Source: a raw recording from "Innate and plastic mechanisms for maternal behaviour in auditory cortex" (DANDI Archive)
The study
Pups away from the nest emit ultrasonic distress calls, and virgin female mice can learn to retrieve them while co-housed with a mother and litter. The authors imaged calcium in excitatory or inhibitory auditory cortex neurons during pure tones, recorded pup calls, or calls morphed faster or slower, to ask how much call sensitivity is innate and how experience and oxytocin shape it.

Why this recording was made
It is one of many, not chosen for its content, and may be uneventful. It belongs to a set from virgins co-housed while slowed pup calls were played; this C57BL/6 female was imaged 24 h after she first retrieved pups. Two-photon imaging in vivo of a calcium indicator (type not recorded) in excitatory neurons; a cell brightens as calcium rises with firing. Calls with changed inter-syllable intervals were played, but sound times are not stored. One grey panel; 230 frames, 0.256 s apart, 0 to 58.62 s, an excerpt of raw frames 154-387 of 2020. Five-frame running mean (1.3 s) and smoothing blur brief events; flickering grain is photon noise. Fixed contrast; no motion or bleaching correction; orientation may be altered; scale not recorded.

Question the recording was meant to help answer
Do excitatory neurons in auditory cortex change their calcium signal while calls of different tempo are played, and which ones?

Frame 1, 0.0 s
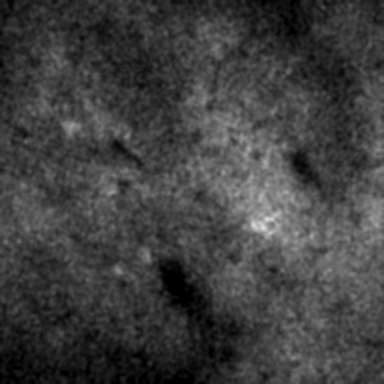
Excitatory neurons of a mouse's auditory cortex carry a calcium indicator here, embedded in neuropil, the felt of dendrites and axons through which they receive thalamic and cortical input. When such a neuron fires, voltage-gated channels let calcium in and the indicator brightens within a fraction of a second; pumps and buffers then clear the calcium more slowly, so a burst outlasts its spikes as a decaying glow. Known work shows that auditory cortex responds to pup calls sparsely, and that experience and oxytocin can widen the range of call tempos it accepts, probably by adjusting excitation and inhibition. This female retrieved her first pups a day earlier, so the test is which cells respond to calls with altered syllable spacing.

At the start, most of the tissue gives a dim, diffuse neuropil signal, with few distinct cell bodies. One bright patch, mottled and partly ring-like, is probably one or two somata with indicator excluded from the nucleus; a smaller wedge-shaped body on the opposite side of the field may be a pyramidal cell. The elongated dark gaps are probably blood vessels, which hold no indicator. A single frame cannot separate firing from high indicator expression, so this serves as the baseline.

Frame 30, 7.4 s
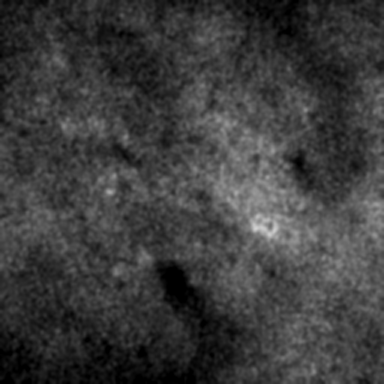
The neuropil starts slightly raised and then quietens: its signal is 8–9% above its low level until about 2.6 s and back at that level by 4.6 s. Since the indicator is in excitatory neurons, this probably reports a fall in their shared dendritic and axonal activity. No large soma shows a clear burst. The brightest cell now reads as a single soma, a ring of indicator-filled cytoplasm around a darker nucleus. It stays about equally bright throughout, so it probably has high indicator expression or steadily raised calcium.

The wedge-shaped body dims within about 2 s, is distinct again near 4.9 s, then fades once more. A small bright body far from it shows from about 1.3 to 3.6 s, and a second, almost half the field away, brightens near 2.6 s, both around the time the neuropil is raised. Weak firing in both could explain this. A slight depth shift from breathing or movement is possible too, but the vessels and the fine texture of the tissue change no more than at other times.

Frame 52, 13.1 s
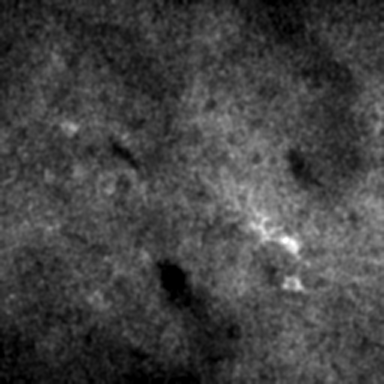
A wedge-shaped excitatory neuron, probably the one noted earlier, fires what looks like a burst: its calcium is rising by 8.4 s, holds part of the soma at the display's limit from about 9.0 to 10.5 s, so the true peak cannot be read, then falls to a faint glow by about 13 s. This fast rise and slow decay fits spike-driven calcium entry followed by slower clearance. A thin process, probably a dendrite invaded by back-propagating spikes, lights up with the soma and fades sooner, as expected where a large membrane area clears a small volume. The vessels and ring-shaped cell barely change, so a depth shift cannot explain this; the cell's earlier flickers may also have been firing.

A crescent-shaped soma nearby rises with it, peaks at 9.7 s and fades by 11–12 s, while the neuropil stays level. From about 12 s a second, different group rises: one body beside the ring-shaped cell and one a little farther away are bright by 13.1 s. The neuropil now rises too, by about 12%, most strongly in the half of the field that holds these two cells. Few somata fire strongly, but this time a wider network is active with them, either call-evoked or spontaneous.

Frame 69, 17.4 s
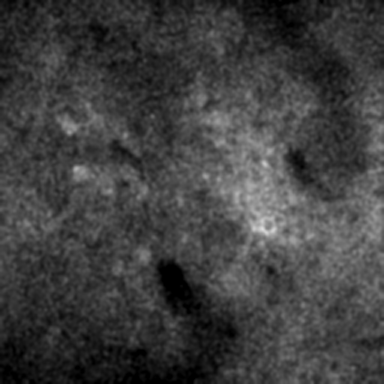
The two neurons that lit up around 13 s return toward baseline at different rates. Both peak near 13.3 s. The body beside the ring-shaped cell takes about 2.3 s to lose half its signal, with a plateau between about 14 and 15 s, so it probably kept spiking after the first burst; it is barely above the neuropil by 17.4 s. The farther body halves in about 1 s and is lost by 14.6–15 s, a course that fits calcium clearance after a single short burst. The vessels change only slightly, so no depth shift is needed to explain its loss.

The neuropil falls back from its 13 s rise by about 15 s, then climbs again by some 6–7% toward 17.4 s. In step with that second climb, a small soma close to the wedge-shaped neuron brightens from about 16.6 s and is distinct at 17.4 s, and the wedge itself recovers slightly. A second episode of activity, with other cells taking part, therefore seems to be starting. Without sound times it cannot be tied to calls.

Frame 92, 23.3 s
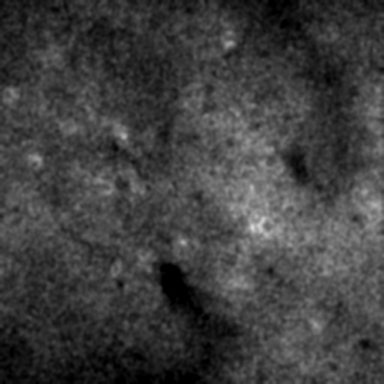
Two modest waves of activity probably pass through the cortex here, each with a different set of excitatory neurons. The neuropil is about 8% above its low level near 18.4 s, when a soma at the end of the large vessel brightens for about a second and a half. It falls to baseline by 20.7 s and rises again, by about 6%, at 22–23 s. The wedge-shaped neuron fades over the whole stretch, while its small neighbour dims and recovers briefly near 20.7 s before fading too.

With the second rise, small bodies emerge at scattered sites: near the large vessel from about 21.2 s, at distant sites by 22.3 s, and several more by 23.3 s. Two of them, almost half the field apart, are the same two that shone together near 2–3 s, which suggests that they tend to be active together. Vessel profiles vary a little, so depth may contribute, but the fine texture of the surrounding tissue changes no more than between any other moments, which favours weak firing.

Near 18.4–19.5 s, a second ring-like soma appears against the persistent cell, so that patch is probably two neighbouring neurons, not one as I favoured at 7.4 s.

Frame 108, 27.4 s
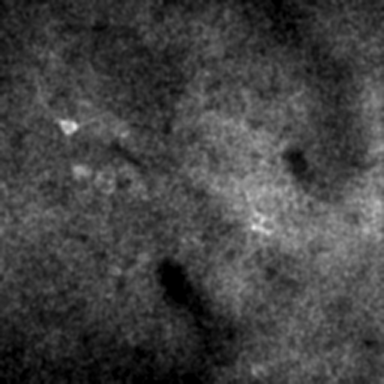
A wedge-shaped excitatory neuron, probably the one that fired near 9 s, appears to burst again. Its soma is barely visible at 25.3 s, outlined at 26.1–26.6 s, then strongly bright at 27.4 s. Thin processes light up from its corners, one running toward the narrow vessel, so calcium has probably risen in proximal dendrites too, as back-propagating spikes would cause. The small soma near it, beside a dim ring-shaped cell, starts to rise at about the same time and is distinct by 27.4 s. Two nearby cells rising together could share input.

That reading gains support from the neuropil, which is flat at 26.1 s but about 10% up by 27.4 s and still climbing across the whole field. The network around these cells is therefore becoming active with them. The vessels change shape only slightly, and the ring-shaped soma beside the second cell changes far less, so depth is at most a small part of this.

Most of the scattered bodies seen at 23.3 s fade by 24.6–25.3 s as the neuropil returns to baseline, which fits decaying weak transients.

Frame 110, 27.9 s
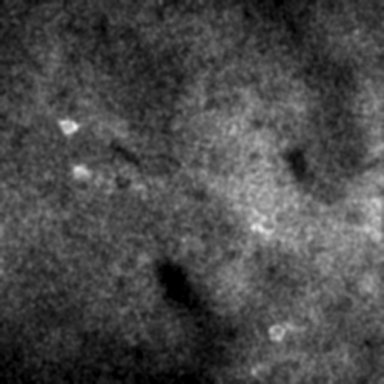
Activity is spreading through the whole imaged network. The neuropil climbs from about 10% to 22% above its low level in half a second, in every part of the field and with no matching change in the vessels or fine tissue texture, so a large population of excitatory dendrites and axons is probably active. A third neuron, far from the wedge-shaped cell and beyond the large vessel, starts to fire with it: absent at 27.4 s, it is faint at 27.6 s and by 27.9 s a clear ring of cytoplasm around a darker nucleus, with a short process, probably a dendrite, lit beside it. A rise this fast fits a burst of spikes, and the running average may still be hiding part of it.

The wedge-shaped neuron stays bright, while the process toward the narrow vessel fades, perhaps because a thin branch clears calcium faster. The small soma near it keeps brightening. Three separated cells, and the tissue between them, have thus become active within about a second. Shared input could do this, whether from a sound or from a spontaneous network event, and call times are unknown.

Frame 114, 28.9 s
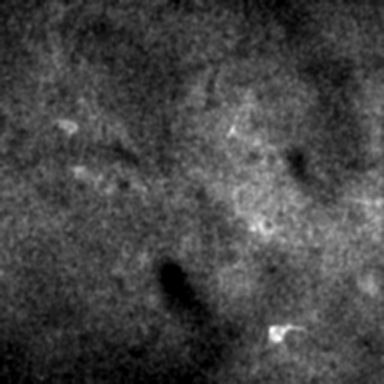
The network-wide surge peaks and starts to subside. The neuropil is highest near 28.2 s, about 23% above its low level, and has dropped to about 14% by 28.9 s. The neuron beyond the large vessel outlasts it: its soma brightens until about 28.7–28.9 s, while the process beside it becomes continuous with the cell body and brightens too. The process is therefore probably this neuron's own dendrite, invaded by the same spikes. Another soma, near the field's edge, and a small forked structure in the bright neuropil, perhaps a dendritic branch, also light up, both strongest near 28.7 s.

The wedge-shaped neuron and the body near it fade mostly after 28.4 s. Each takes about 1 s to lose half its signal, as quick as the wedge's fall once it dropped below the display's limit after its first burst, so calcium clearance accounts for it. Different cells therefore reach their peaks up to a second apart within one shared event, as expected if each fires its own spike pattern on top of a common drive.

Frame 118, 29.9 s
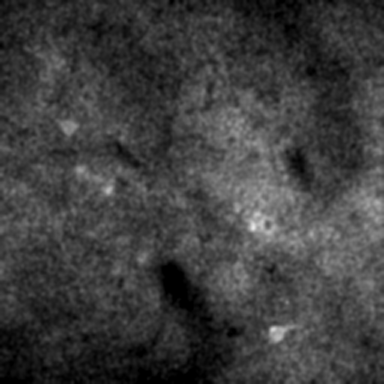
The surge is over and the cells are clearing calcium. The neuropil falls from about 14% to about 4% above its low level within this second. The neuron beyond the large vessel has probably stopped its burst: its soma stays bright to about 29.4 s, then dims by 29.9 s, and its dendrite loses signal most clearly toward the far end. A thin branch should clear faster than a soma, having more membrane for its volume. The forked structure in the bright neuropil and the soma near the field's edge fade at the same time.

The narrow vessel sharpens slightly, so a small change of focus is possible, but falling calcium after a common event is enough to dim separate cells together. The wedge-shaped neuron keeps a full triangular outline at low brightness, which fits real decay since 28 s. One small body behaves differently: next to the small soma near the wedge, the rim of the dim ring-shaped cell brightens from 29.4 s while everything else falls, so that neuron probably fires late.

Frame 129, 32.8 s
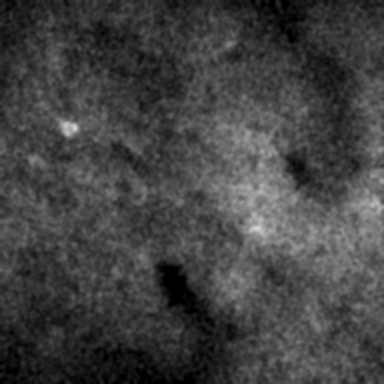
The cortex passes through a short quiet spell and then becomes active again. The neuropil drops to its low level by about 30.5 s, then climbs steadily to about 11% above it at 32.8 s. The neuron beyond the large vessel is faint by 30.5 s and nearly gone by 31.0 s. It takes about 1.5 s to lose half its signal, slower than the wedge-shaped neuron after 28 s, so calcium clearance explains the loss and its appearance near 27.6 s stands as firing.

The wedge-shaped neuron starts to brighten at about 31.0 s and is strongest at 32.8 s, with a short process, probably a dendrite, joined to one corner. A rise over more than a second fits calcium building up during repeated spiking. The small soma near it brightens briefly with the start of this rise, peaking near 31.2 s, and another small body, one of the pair seen near 2–3 and 23 s, appears by 32 s. The narrow vessel blurs and the wedge's outline turns rounder with bright lobes, so a slight shift of focus may colour these shapes, but it would not lift the neuropil across the field.

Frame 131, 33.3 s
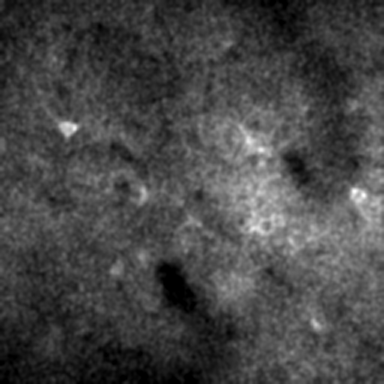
A second network-wide event is building, and several excitatory neurons light up with it. The neuropil rises from about 11% to 17% above its low level in half a second, across the whole field. Within the same time a crescent-shaped soma sharpens near the narrow vessel, a triangular soma with a process appears in the bright neuropil, and small bodies show beside the large vessel and far beyond it. At the field's edge, a hazy patch becomes a bright ring-shaped soma with a process. The crescent is the cell that fired with the wedge-shaped neuron near 9.5 s, so it can be active in more than one combination.

A depth shift could also bring cells into view together, and the vessel outlines do vary slightly. But the large vessel stays in place and the fine texture of the tissue hardly changes, so firing is the likelier cause. The wedge-shaped neuron stays bright as its rounded body becomes a triangle again, with thin dendrites leaving its upper corners, which fits calcium still raised by spiking. A shared, call-driven response is possible, as is a spontaneous one; without sound times they look the same.

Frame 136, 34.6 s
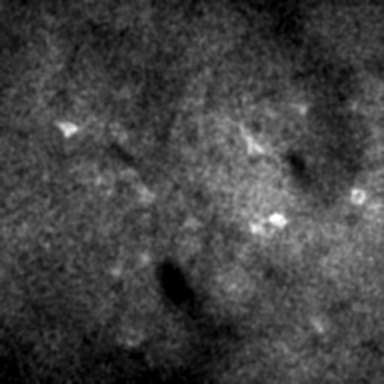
The second network-wide event reaches its peak, and more neurons fire together here than at any time so far. The neuropil is highest near 33.8 s, about 19% above its low level and up by a similar share in all four quarters of the field. An excitatory neuron beside the persistent ring-shaped soma brightens from about 33.0 s and peaks at 34.3 s. The ring-shaped neuron at the field's edge and the triangular one in the bright neuropil, probably a pyramidal cell with a tapering dendrite, both peak at 34.0 s, as do the crescent-shaped soma, the small body far beyond the large vessel and another body between the vessels. The wedge-shaped neuron stays bright.

Most of these cells start to rise within about half a second of each other, which points to shared input or strong mutual excitation. The vessels and the fine tissue texture match those just before and after, so refocusing is a poor explanation. By 34.6 s the neuropil has already fallen by half and the edge and pyramidal cells are dimming, while the neuron beside the persistent soma is still intense. Call times are unknown.

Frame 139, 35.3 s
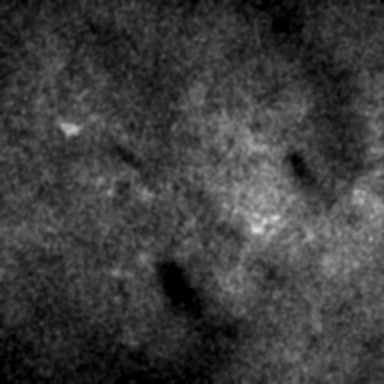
The network falls quiet and the cells that fired together clear their calcium. The neuropil is back at its low level by 35.1–35.3 s. The neuron beside the persistent soma, intense at 34.6 s, loses most of its signal by 35.3 s, and the pyramidal cell with the tapering process, the ring-shaped neuron at the field's edge and the small body far beyond the large vessel fade over the same 0.7 s. They take about 0.8–1.0 s from their peaks to lose half their signal, close to the wedge-shaped neuron's 1.0 s after 28 s. Cells that stop firing together should clear nearly in step, so this shared fade fits the end of one event and does not need a loss of focus. The vessels lengthen a little, but the tissue texture is as stable as before.

The persistent patch stays fairly bright but mottled, consistent with high indicator expression. The wedge-shaped neuron dims more modestly and keeps its triangular outline, so it probably goes on spiking a little after the others have stopped.

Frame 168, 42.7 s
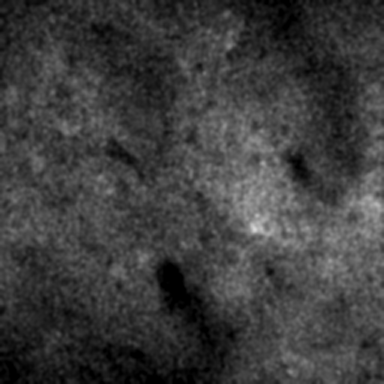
The wedge-shaped excitatory neuron probably fires once more, then falls quiet. Its soma dims by 36.6 s, brightens again at about 38 s, then fades, losing half its signal in about 1 s, until little is left at 40.2 s and only a faint trace at 42.7 s. That decline matches its earlier falls and fits calcium clearance.

The small body far beyond the large vessel, last bright near 34 s, fires again on its own: it starts to rise at about 35.3 s, peaks at 36.6 s with a faint stalk, perhaps its dendrite, and is gone by 37.9 s, halving in about 0.8 s as it did before. A straight process at the field's edge shines at 38.9 s, is faint at 40.2 s and is lost by 41.5 s. It is probably a dendrite with a calcium rise, but a thin branch passing through focus would look similar.

The persistent ring-shaped soma keeps its signal while a bright spot beside it, perhaps a dendrite cut across, comes and goes between 38.9 and 41.5 s. The neuropil stays within about 4% of its low level, with only a slight bump near 38.4 s, so this stretch has isolated firing without the network-wide surges seen before it.

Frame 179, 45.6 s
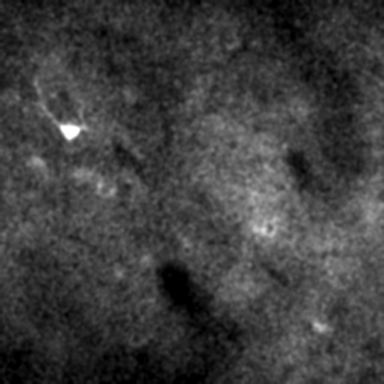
A modest network event comes first, then the wedge-shaped excitatory neuron fires a strong burst. The neuropil climbs from near its low level at 43 s to about 10% above it at 44.5 s, and small bodies appear with it: one beside the narrow vessel from about 43.8 s, two flanking the wedge, and the one far beyond the large vessel by 44.5–45 s. Several are the sites that lit up together near 23 s, so the same loose group seems to have become active again. The tissue texture also changes slightly here, so refocusing may contribute.

The wedge follows as the neuropil falls. At 45.1 s its soma is a faint patch; by 45.6 s it is a solid triangle at the display's limit, as near 9.5 s, so its peak cannot be read or ranked against that burst. Two thin dendrites light up from its upper corners, one long and one short, consistent with back-propagating spikes opening calcium channels along them. Nearby bodies change far less over the same 0.5 s, so a large calcium rise is much likelier than a change of depth. The link to calls is unknown.

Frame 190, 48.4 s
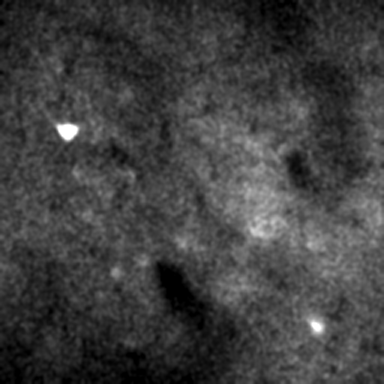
The wedge-shaped excitatory neuron holds high calcium after its burst, while two other cells fire in turn. Part of its soma stays at the display's limit throughout, but the area at the limit is largest from about 46.1 to 47.4 s, almost half as large again as near 9.5 s, and has shrunk by about a quarter by 48.4 s. Calcium is therefore probably starting to fall from the largest rise so far. Its long dendrite is brightest near 46.6 s and fades to a trace by 48.4 s, ahead of the soma, which fits faster clearance from a thin branch.

The body below the wedge, next to the dim ring-shaped soma, rises sharply from about 45.8 s, peaks near 46.8 s and is almost gone by 48.4 s. It loses half its signal in about 1 s, as it did after 28 s, so a burst followed by ordinary clearance explains both rise and fall.

The small body far beyond the large vessel fades by 46.6 s, then rises again from 47.4 s and is much brighter at 48.4 s than at 45.6 s. The neuropil, back at its low level at 47.6 s, rises by about 7% with it, so this second burst is probably part of another modest network event.

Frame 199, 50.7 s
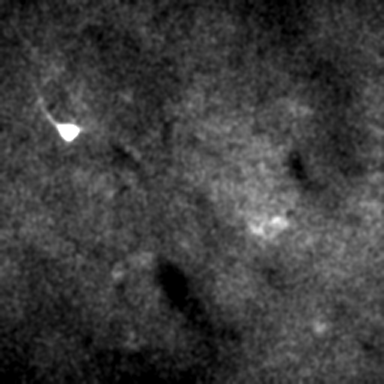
The wedge-shaped neuron probably starts a new round of spiking. The part of its soma at the display's limit goes on shrinking until about 48.6–49.2 s, then grows again by nearly half by 50.7 s. Its long dendrite follows the same course, returning from about 49.7 s and bright and continuous with the soma by 50.7 s, as another corner extends into a short process. Soma and dendrite rising together fit new back-propagating spikes better than refocusing, although the narrow vessel lengthens a little over the same period.

The neuron far beyond the large vessel peaks at about 48.6 s, halves in about 1.5 s and is faint by 50.7 s, a gradual fall that fits calcium clearance. The neuropil stays about 6–7% raised until 49.2 s and is back at its low level by 50.7 s, so the modest network event ends before the wedge's new peak. Beside the persistent ring, the neighbour that fired near 34 s brightens into a compact spot and peaks near 50.7 s, probably firing as well. These two cells are therefore active while the wider network is quiet.

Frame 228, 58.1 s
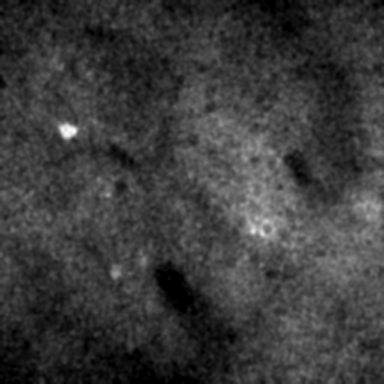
The wedge-shaped excitatory neuron probably clears part of its calcium, bursts again and then starts to recover. Its soma drops below the display's limit by 53.2 s, with its long dendrite already nearly lost at 52.0 s. Both return by 54.3 s, and by 55.5 s a second short process has also lit up, as renewed back-propagating spikes would cause. By 58.1 s the dendrite is gone and the soma is smaller and dimmer. Soma and dendrite again rise and fall together, which favours firing, though the soma's lobed outline in the dip leaves room for some change of focus. The persistent ring is complete at both 55.5 and 58.1 s, so the final fall is mostly calcium clearance.

Other cells join in. The distant pair active together near 2–3, 23 and 44 s brightens again at 53–54 s, with a third body at the field's edge, and a small soma beside the large vessel rises from about 54.3 s, peaks near 55.8 s and fades by 58.1 s. The neuropil rises by about 6% near 55.3 s and is at its low level again by 56.8 s, a weak network event whose link to calls is unknown.

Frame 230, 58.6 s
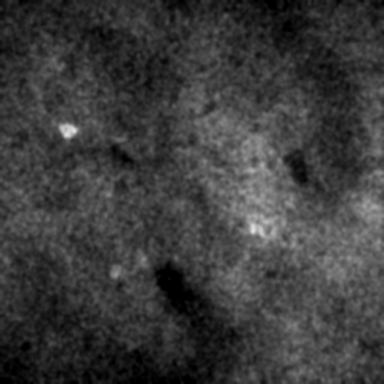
The wedge-shaped excitatory neuron probably keeps clearing calcium after its last burst. Its soma dims steadily over this half second while its outline hardly changes, and no dendrite relights, so there is no sign of renewed spiking. A slightly darker spot inside, perhaps the nucleus, stands out more as the soma falls further below the display's limit.

The persistent ring loses its closed outline within a frame or two while the bright spot beside it remains, which is too abrupt for calcium clearance, so a small change of focus is likely here and could slightly exaggerate the wedge's fall. The small soma beside the large vessel dims only slightly.

The neuropil stays at its low level. The excerpt thus ends between network events, with the wedge as its most convincing active cell and its bursts still unlinked to call tempo without sound times.

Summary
Excitatory auditory cortex neurons integrate thalamic and cortical input through their dendrites. Spiking opens calcium channels and brightens the indicator, and slower clearance leaves a decaying glow. Two levels of activity show in this movie. One wedge-shaped neuron, probably pyramidal, dominates the single cells. It bursts at 8.4–10.5 s, fires again at about 28, 31–34 and 38 s, and from 45.1 s stays raised for about 13 s in three waves, its dendrites lighting up with the soma. Around it, the neuropil rises across the whole field again and again: by about 23% at 28.2 s and 19% at 33.8 s, and by 6–12% near 13, 18, 22.5, 44.5, 48.5 and 55.3 s. Separate neurons light up with these rises: two at 13.3 s, at least five at 28–29 s and eight or more at 33–34 s. Most lose half their signal in about 0.8–1.5 s, whether they fire alone or together. Vessels and fine tissue texture stay stable through the two largest events, so these are probably network activity and not depth shifts, although small focus changes occur, mainly near 43–46 s and at the end.

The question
The movie answers this partly. Excitatory neurons do change their calcium signal: the wedge most convincingly, then the neuron below it (17.4, 28.2, 31.2, 46.8 s), the one beyond the large vessel (27.4–31 s), the small one far beyond it (34, 36.6, 45.3, 48.6 s), the one beside the persistent soma (34.3, 50.7 s), a crescent-shaped cell (9.7, 34 s), the pyramidal and edge cells (34 s) and two near the persistent soma (13.3 s). The persistent ring-shaped soma shows no convincing burst. Many of these cells fire during field-wide neuropil rises, which in mouse visual cortex reflect summed activity of many axons and dendrites and are more reliable than the responses of single cells (PMC5519560). Whether calls or their tempo caused any of this cannot be answered, because sound times are missing and spontaneous network events would look the same. The 1.3 s running mean and clipping also hide onset order and the wedge's true peaks.

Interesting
1. The neuropil rises recur about every 5.2 s on average, in each quarter of the field, and shuffling the trace rarely or never gave so regular a rhythm. Repeated sound presentation could do this, as could a slow cortical rhythm. My confidence in the rhythm is moderate and in its cause low: there are only about eleven cycles, some nearly empty, and two other recordings from this mouse, smoothed more, show no clear rhythm. Aligning the full recording to the sound log, with silent blocks, would test it.

2. Two small bodies almost half the field apart brighten together at about 2–3, 23, 44.5 and 53.5 s (correlation 0.82, not matched by any time-shifted comparison), a third at the field's edge often joining them. They may belong to one ensemble. Confidence is moderate: the tissue texture at those times is no more alike than at others, which argues against a recurring depth, but depth was not measured. Motion-corrected correlations over all 2020 frames would test it.

3. The wedge's signal after 45.1 s swells three times, near 46–47, 50–51 and 55–56 s, and its long dendrite swells each time, most at the first. This suggests renewed spiking, with dendritic calcium following the soma. I am fairly sure of the three waves and less sure of dendritic strength, since focus could alter a thin branch, and in slices some branches take in little calcium from back-propagating spikes (PMC8979587). Fast volumetric imaging with targeted electrical recording would separate these.

